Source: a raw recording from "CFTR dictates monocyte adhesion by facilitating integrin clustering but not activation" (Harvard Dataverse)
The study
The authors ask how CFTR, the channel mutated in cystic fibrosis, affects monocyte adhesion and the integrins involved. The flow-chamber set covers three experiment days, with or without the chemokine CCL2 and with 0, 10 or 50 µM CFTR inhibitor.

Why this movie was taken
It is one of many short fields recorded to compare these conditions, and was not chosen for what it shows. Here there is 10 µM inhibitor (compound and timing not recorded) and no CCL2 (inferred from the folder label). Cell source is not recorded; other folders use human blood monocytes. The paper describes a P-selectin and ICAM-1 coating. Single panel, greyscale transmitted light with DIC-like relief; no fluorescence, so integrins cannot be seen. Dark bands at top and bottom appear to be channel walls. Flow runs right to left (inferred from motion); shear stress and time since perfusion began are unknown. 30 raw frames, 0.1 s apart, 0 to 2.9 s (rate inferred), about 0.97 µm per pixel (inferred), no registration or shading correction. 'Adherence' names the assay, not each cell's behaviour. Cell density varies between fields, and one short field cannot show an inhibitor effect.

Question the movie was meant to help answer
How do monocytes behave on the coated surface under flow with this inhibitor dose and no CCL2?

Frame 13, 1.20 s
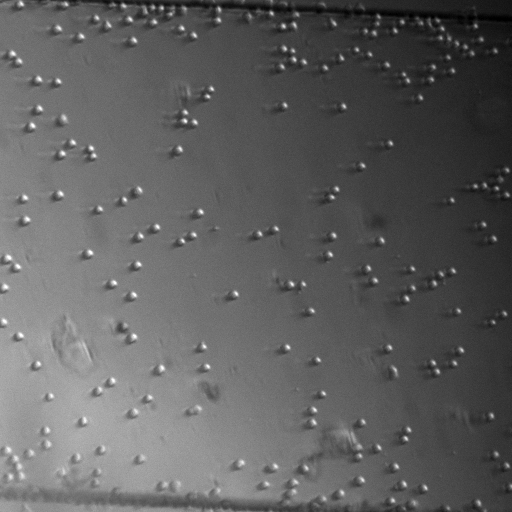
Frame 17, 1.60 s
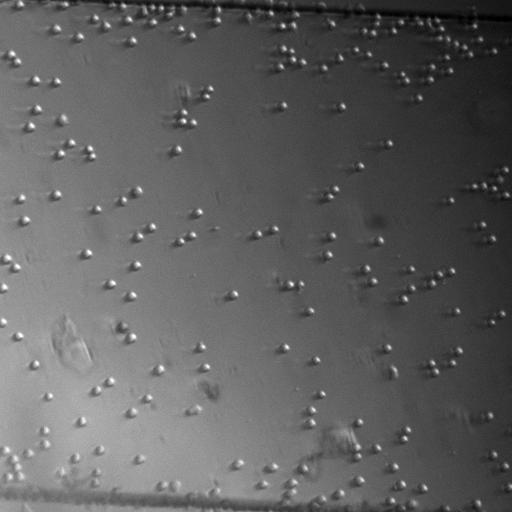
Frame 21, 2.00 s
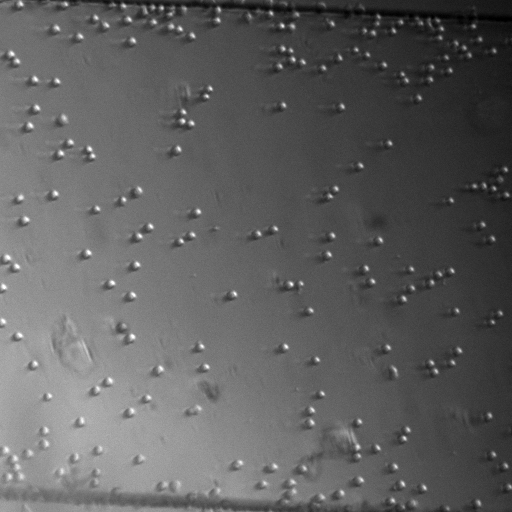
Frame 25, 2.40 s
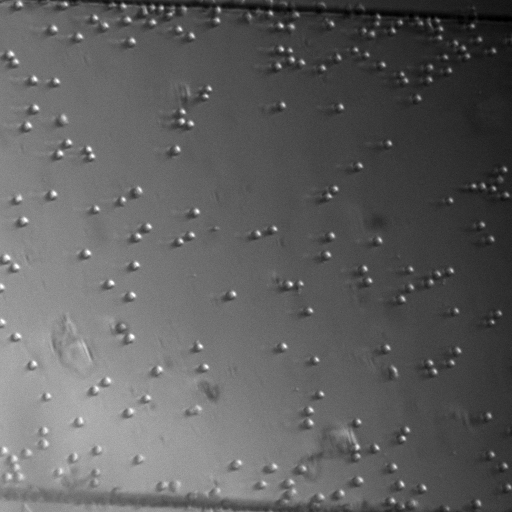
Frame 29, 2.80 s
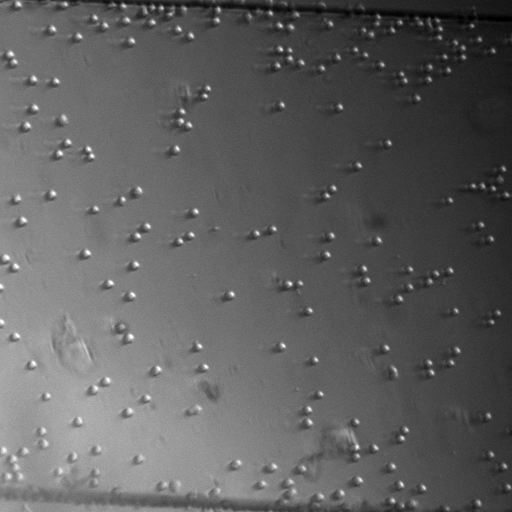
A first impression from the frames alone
One monocyte is released, travels about 270 µm, is held briefly beside another cell and is lost again. As the notes record, this cell leaves between 1.7 and 1.8 s, stops at 1.9 s just downstream of a slow cell, and is swept off by 2.3 s. It is a full release, capture and loss cycle in about half a second. Its stopping place in the lee of another monocyte suggests flow shelter or L-selectin to PSGL-1 contact as well as the coating. A pause of about 0.3 s fits few bonds. One event cannot tell these apart.

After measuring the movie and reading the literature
A monocyte breaks loose, briefly re-sticks, leaves again
In one movie, one white blood cell let go of the surface, was carried about 270 µm in under 0.2 s, stopped for about a quarter of a second beside another cell, and was washed away again.

What could not be tested comes first: there is one event, no receptor label, no blocking and no cell height, and the source paper could not be opened. The movie can show what the cell did, not what held it.

Monocytes on a P-selectin and ICAM-1 surface roll, let go and sometimes catch again. One cell does all of this here, in 1 of 6 movies. A slow cell at x=448 px is present in frame 18 and absent in frame 19. Its flight is recorded as motion blur: the frame 19 streak ends near x=310, the frame 20 streak starts near 315 and runs into a new spot at 172, and the streak heights join. The flight is about 268 µm at 1.3 mm/s or more. Spot strength gives a hold of about 0.25-0.3 s. Streaks in frames 23-24 carry it out. The spot is visible in raw frames, and brightness and frame differences are flat, so display and splicing did not make it. An unrelated runner in the same lane enters from the edge, is faster and does not stop. The 'different cell' objection is unlikely, about 5%.

The neighbour's role is close to even, about 60% likely. For it: the cell stopped one diameter downstream of a slow resident in its path, and the resident's largest 2-frame step of 28 came during the hold. Such steps are 76 of 4,900 overall, and of 9 cells passed within 10 px only this one stepped clearly. Image-paste controls put the bias at about 0.1 px. Against it: the same flight passed 8 other cells within 10 px, 4 of them at 5 px or less, without stopping. Counting the exit and the second runner, 28 of 29 encounters gave no hold. Nearness alone is therefore not enough, though differing heights could explain misses. In this crowded strip 31% of lane positions are as close to a cell, and 34 of 175 cells make at least one step that large. While held, the cell crept about 9 px/s and drew away from the resident, as in rolling on the coating.

A wake alone should not stop such a cell, so some bond is inferred; surface or cell bond cannot be separated. In five other movies short hops appear in all, a full cycle in none. Nothing here bears on the inhibitor.

Secondary tethering of monocytes on adherent leukocytes is described in PMC6527602, and tether breakage with jumps on P-selectin in PMC4928115. What remains is one clean example, not a new principle.

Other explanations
1. Coating alone, neighbour by chance: about 40%. For: lane null 0.31; 28 of 29 close encounters gave no hold; the cell crept and drew away while held, as in rolling. Against: the resident's step coincides with the hold.

2. Flow shelter without a cell-cell bond: within the leading reading, not separable. For: the stop is in the lee. Against: a wake alone should not slow a cell from over 1 mm/s to about 0.01 mm/s, so some bond to coating or cell is needed (inference).

3. Cell-cell bond (secondary tethering): within the leading reading, not separable. For: described for monocytes. Against: no molecular evidence; cells closer to the flight line did not hold it.

4. A different cell from upstream or another height: about 5%. Against: streak continuity; the unrelated runner enters from the edge, is faster and does not stop.

5. Image artefact or splice: under 1%.

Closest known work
Nearest: PMC6527602 (opened), a review of L-selectin. It states that L-selectin/PSGL-1 in trans is responsible for monocyte adhesion by secondary tethering and rolling on already adherent leukocytes. Same: a flowing monocyte held at an adherent leukocyte. Differs: there, molecules are identified; here one event on a P-selectin and ICAM-1 coating, no molecule, and the neighbour's role unproven. Left as new: only that source, flight, brief hold and loss of one cell are seen in one recording; no new principle.

PMC4928115 (opened in passages), neutrophils rolling on P-selectin at 10 dyn/cm²: tether breakage gives a forward microjump. Same: sudden motion on bond loss. Differs: cells stay bound; no long flight and re-hold.

PMC4474963 (abstract only), simulated neutrophil tethering by P-selectin/PSGL-1.

Modelling of hydrodynamic recruitment is recalled from memory; checks did not find it here.

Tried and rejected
- Recoil of the source's neighbour: an apparent 0.6 px upstream jump shrinks to about 0.2-0.3 px after image-paste controls. Not used.
- Pooled proximity: 11 of 18 landings within 12 px of a cell, against 5.7 expected for lane positions and 7.4 for typical cells. Most are short hops of grouped cells, picked by eye; no preference for neighbours shown.
- Free-flow capture elsewhere: a cell appears at (498,103) in frame 11 of 20220914_NA_Adherence_field_2, 10.6 px from the nearest cell, but too near the edge to trace.
- Streak counts between movies: the filter also picks up cell shadows; no rates or inhibitor effect drawn.
- 'Few bonds' from the short pause: not testable at 10 frames/s with one event.

